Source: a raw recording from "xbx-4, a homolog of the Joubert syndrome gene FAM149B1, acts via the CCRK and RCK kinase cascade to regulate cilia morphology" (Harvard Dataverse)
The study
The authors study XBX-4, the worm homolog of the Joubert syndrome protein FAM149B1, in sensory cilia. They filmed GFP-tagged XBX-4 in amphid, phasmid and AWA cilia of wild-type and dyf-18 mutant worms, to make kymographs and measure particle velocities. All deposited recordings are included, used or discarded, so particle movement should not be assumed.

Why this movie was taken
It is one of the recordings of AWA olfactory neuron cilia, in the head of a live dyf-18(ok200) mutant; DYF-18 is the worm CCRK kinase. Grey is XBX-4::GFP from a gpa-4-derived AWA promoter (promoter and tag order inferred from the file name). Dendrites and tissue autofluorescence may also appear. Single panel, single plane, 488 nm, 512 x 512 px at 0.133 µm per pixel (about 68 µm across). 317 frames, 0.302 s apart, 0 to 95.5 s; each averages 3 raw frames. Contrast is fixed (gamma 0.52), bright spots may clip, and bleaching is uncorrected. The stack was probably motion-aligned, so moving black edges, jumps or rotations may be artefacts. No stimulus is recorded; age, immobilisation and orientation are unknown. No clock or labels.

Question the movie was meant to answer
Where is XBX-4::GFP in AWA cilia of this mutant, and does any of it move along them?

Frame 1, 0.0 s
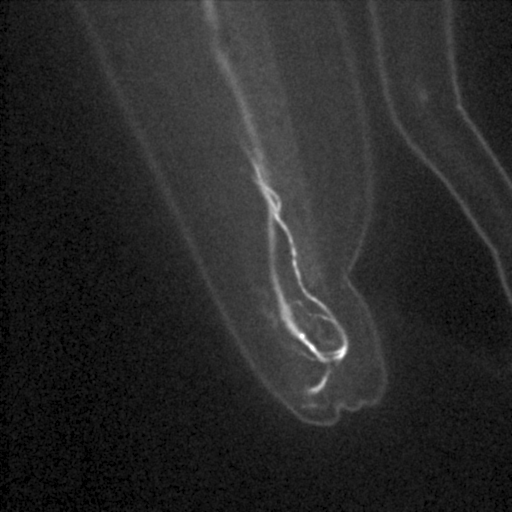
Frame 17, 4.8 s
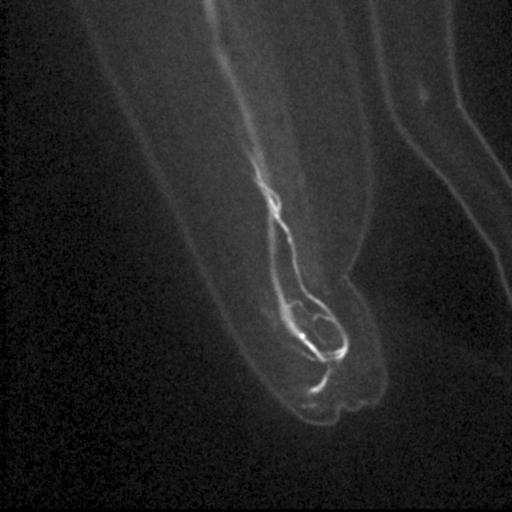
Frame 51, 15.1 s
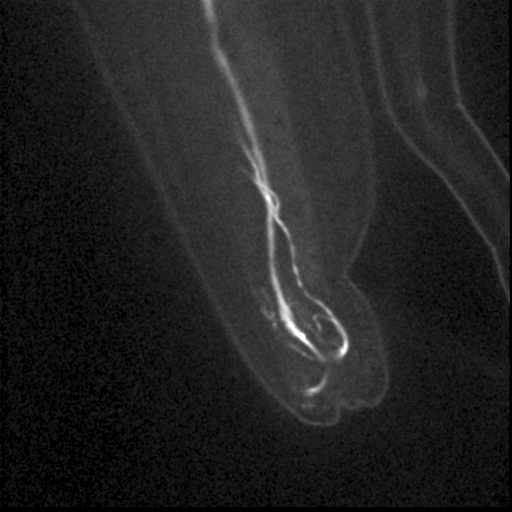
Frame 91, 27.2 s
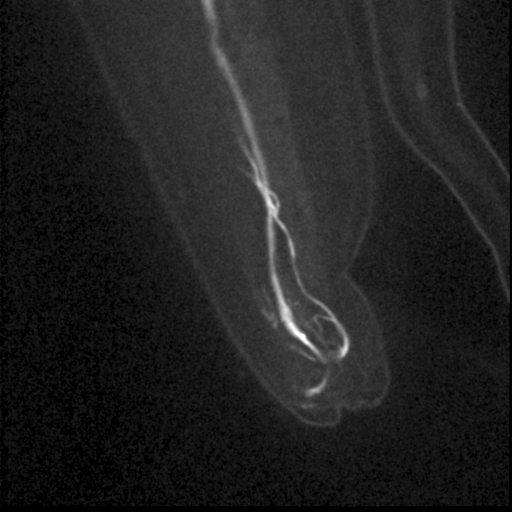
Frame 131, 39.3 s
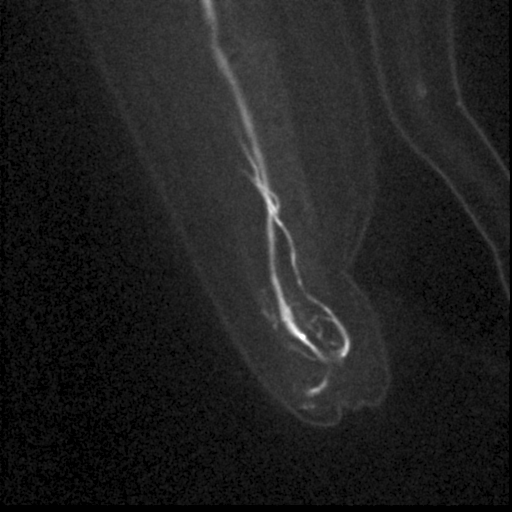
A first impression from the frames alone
XBX-4 trains run outward unusually fast for worm ciliary transport. Beads cross the returning filament from the bend to the small loop along the same path throughout, at 1.6-1.9 µm/s (notes' measurements). Beads sit at different points in close-ups at 54.4, 57.1 and 75.6 s. In other worm cilia, OSM-3 alone moves trains at about 1.2 µm/s (PMC3112216). Foreshortening in one plane can only lower the apparent speed. Inference: loss of DYF-18/CCRK, a neuron-specific motor setting, altered axonemal tracks or a warm preparation could raise it. One mutant recording cannot choose.

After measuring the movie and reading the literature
Ciliary cargo speeds up along mutant worm cilium
In one overlong smell-neuron cilium of a dyf-18 mutant worm, particles of the protein XBX-4 set off at the ordinary slow speed, about 0.75 micrometres per second, and cruise at about 1.65 past a bend, faster than the usual 1.2 to 1.3; another animal of the same strain shows only about the usual speed, and no normal worm could be measured.

First, what could not be tested: no wild-type movie gave a speed above its shuffled control on the paths traced (2 of 2), temperature is unknown, and there are no motor mutants. So whether loss of DYF-18 speeds transport is untested, and one result is against it.

The beads are real traffic. In the main movie streaks run from the bend to the small loop throughout, at about 1.65 um/s: 1.69 pooled and 1.71, SD 0.23, for 28 streaks, 1.61-1.75 in six time windows. Synthetic streaks are recovered and shuffled frames lose the peak. The neighbouring dendrite is still, so alignment did not make them. Each frame averages three raw frames over 0.3 s, which blurs a bead by about 0.5 um but does not change slope. A single plane can only shorten speeds.

The first reader saw only the fast half. The stream begins just past the dendrite end at 0.68-0.80 um/s, keeps this for about 8 um, then rises to about 1.6 over the next 5. The start matches the published middle-segment speed, 0.75-0.77, and the rise resembles the known step to 1.19-1.30 in distal segments, which is gradual in phasmid cilia. A filament in 016, straight in projection, also rises, from 0.78 to at least 1.25; its last value, 1.54, overlaps a static spot. The rise is thus seen in 2 of 4 dyf-18 movies. The plainest reading, inferred, is ordinary two-speed intraflagellar transport in an elongated cilium.

The high cruise speed is clear in 1 of 4 dyf-18 movies. In 024 trains move at about 1.0-1.3 um/s and show no rise, though its base was not found. Genotype alone therefore does not set the speed. Tilt is a weak excuse: it would need some 10 um of depth along a stretch that stays sharp (trigonometry, not measured). Temperature or animal differences are likelier, though the normal proximal speed in the main movie argues against simple scaling. Inward speeds do not help decide, because those in 024 are not above shuffle.

The record says the authors deposited kymographs and velocities for these cilia; the article was not readable. Other AWA work measured only the proximal stalk, and AWA is said to lack clear middle and distal segments. What may remain new is the speed profile along this long filament. Next: local velocity profiles at set temperature in wild type and dyf-18, with kinesin-II and osm-3 mutants.

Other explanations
1) Loss of DYF-18 speeds the motor: ~0.1. For: main 1.65, far end of 016. Against: 024 is 1.0-1.3. No wild-type value; untested.
2) Warm preparation or another per-animal factor behind the excess: ~0.45. For: main differs from 024 despite shared pixel size and frame interval. Against: the proximal speed is already the textbook value, and dividing it by 1.3 gives 0.53-0.62. The faster inward traffic in main (2.63 vs 1.46) is not good support: the 024 inward peak is below its shuffled control (2.3 vs 2.7). Temperature unknown; untested.
3) Fixed calibration error: ~0.1. It could not make main differ from 024; it could inflate all.
4) Tilt in depth: ~0.1 as the main cause of the rise or of 024's slowness; it can only lower speed, so cannot make 1.65. By trigonometry (inference, not measured), lowering 1.65 to 0.75 needs a ~63 degree tilt, i.e. ~8 um of depth over the 4 um slow limb before the bend; lowering it to 1.15 needs ~46 degrees, ~10 um of depth over 024's 10 um stretch. Both should leave focus. Milder tilt could distort the bend and 016.
5) AWA-specific faster OSM-3 or altered axoneme in a long cilium: ~0.2, untested; 024 argues against it unless animals vary.
6) Second dendrite or other process with vesicle traffic: ~0.05; streaks run on from the dendrite end round the bend while the dendrite is still.
7) Alignment or drift: <0.02 (still dendrite, shuffled control).

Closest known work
Nearest: PMC3112216 (opened): dynein subunits in other C. elegans sensory cilia, middle 0.75-0.77 and distal 1.19-1.30 um/s. Same two-speed pattern; different cargo and cell, slower distal speed. PMC9300729 (opened): anterograde speed rises gradually from ~0.5 to >1 um/s in wild-type phasmid cilia; same shape of profile. Left as new: the profile in a long dyf-18 AWA filament with XBX-4 as marker, and a ~1.65 um/s cruise in one animal; both may be in the unread source paper.
PMC11593760 (opened): IFT in AWA measured only in the proximal stalk; its table was not seen. PMC9391949 (opened): loss of dyf-18 or dyf-5 elongates cilia; AWA lacks clear middle/distal segments; no speed in the passages read. PMC3555793 (opened): MOK knockdown raises anterograde speed from ~0.4 to ~0.6 um/s in mammalian cells, retrograde unchanged; a precedent for rival 1 with a related kinase. PMC11043347, PMC7979750, PMC6624019, PMC13126320, PMC11217292: opened, no AWA distal speed in the passages read. PMC6482063, guessed from memory as the 2019 CCRK/MAK paper, is not in the collection.

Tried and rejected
Measurements against or unusable: (1) dyf-18_024: trace B 13.5-22.5 um reads 1.03-1.16, tracks n=18, mean 1.18, SD 0.19, peak/median 4.2 vs 2.5 shuffled; trace B 1.5-4.5 um reads 1.24, 1.26, 1.44 (last one four-block range 0.64-1.49, on the edge of a static strand); trace A n=19, mean 1.21, but peak/median 2.5 is below shuffled 2.8. Inward peaks in 024 are below shuffle. (2) The middle of trace B and most of trace A jumped onto a static strand and were excluded. (3) dyf-18_016: windows 0.78, 0.85, 0.91, 0.97, 0.99, 1.12, 1.25, 1.54; the last overlaps a bright static spot; no shuffled control was run on 016, though streaks are plain in its kymograph. (4) dyf-18_031: no train speed on the one path traced; image jitter. (5) Wild type: 051 gives 0.93-0.99 at peak/median 1.4 and 1.2 vs shuffled 1.4; 088 0.90 at 1.1 vs 3.2; no number claimed. (6) Main inward 3-10 um is below shuffle. (7) No published temperature-speed curve found. (8) Not run: depth of the filament, wild-type control on other paths, motor mutants.

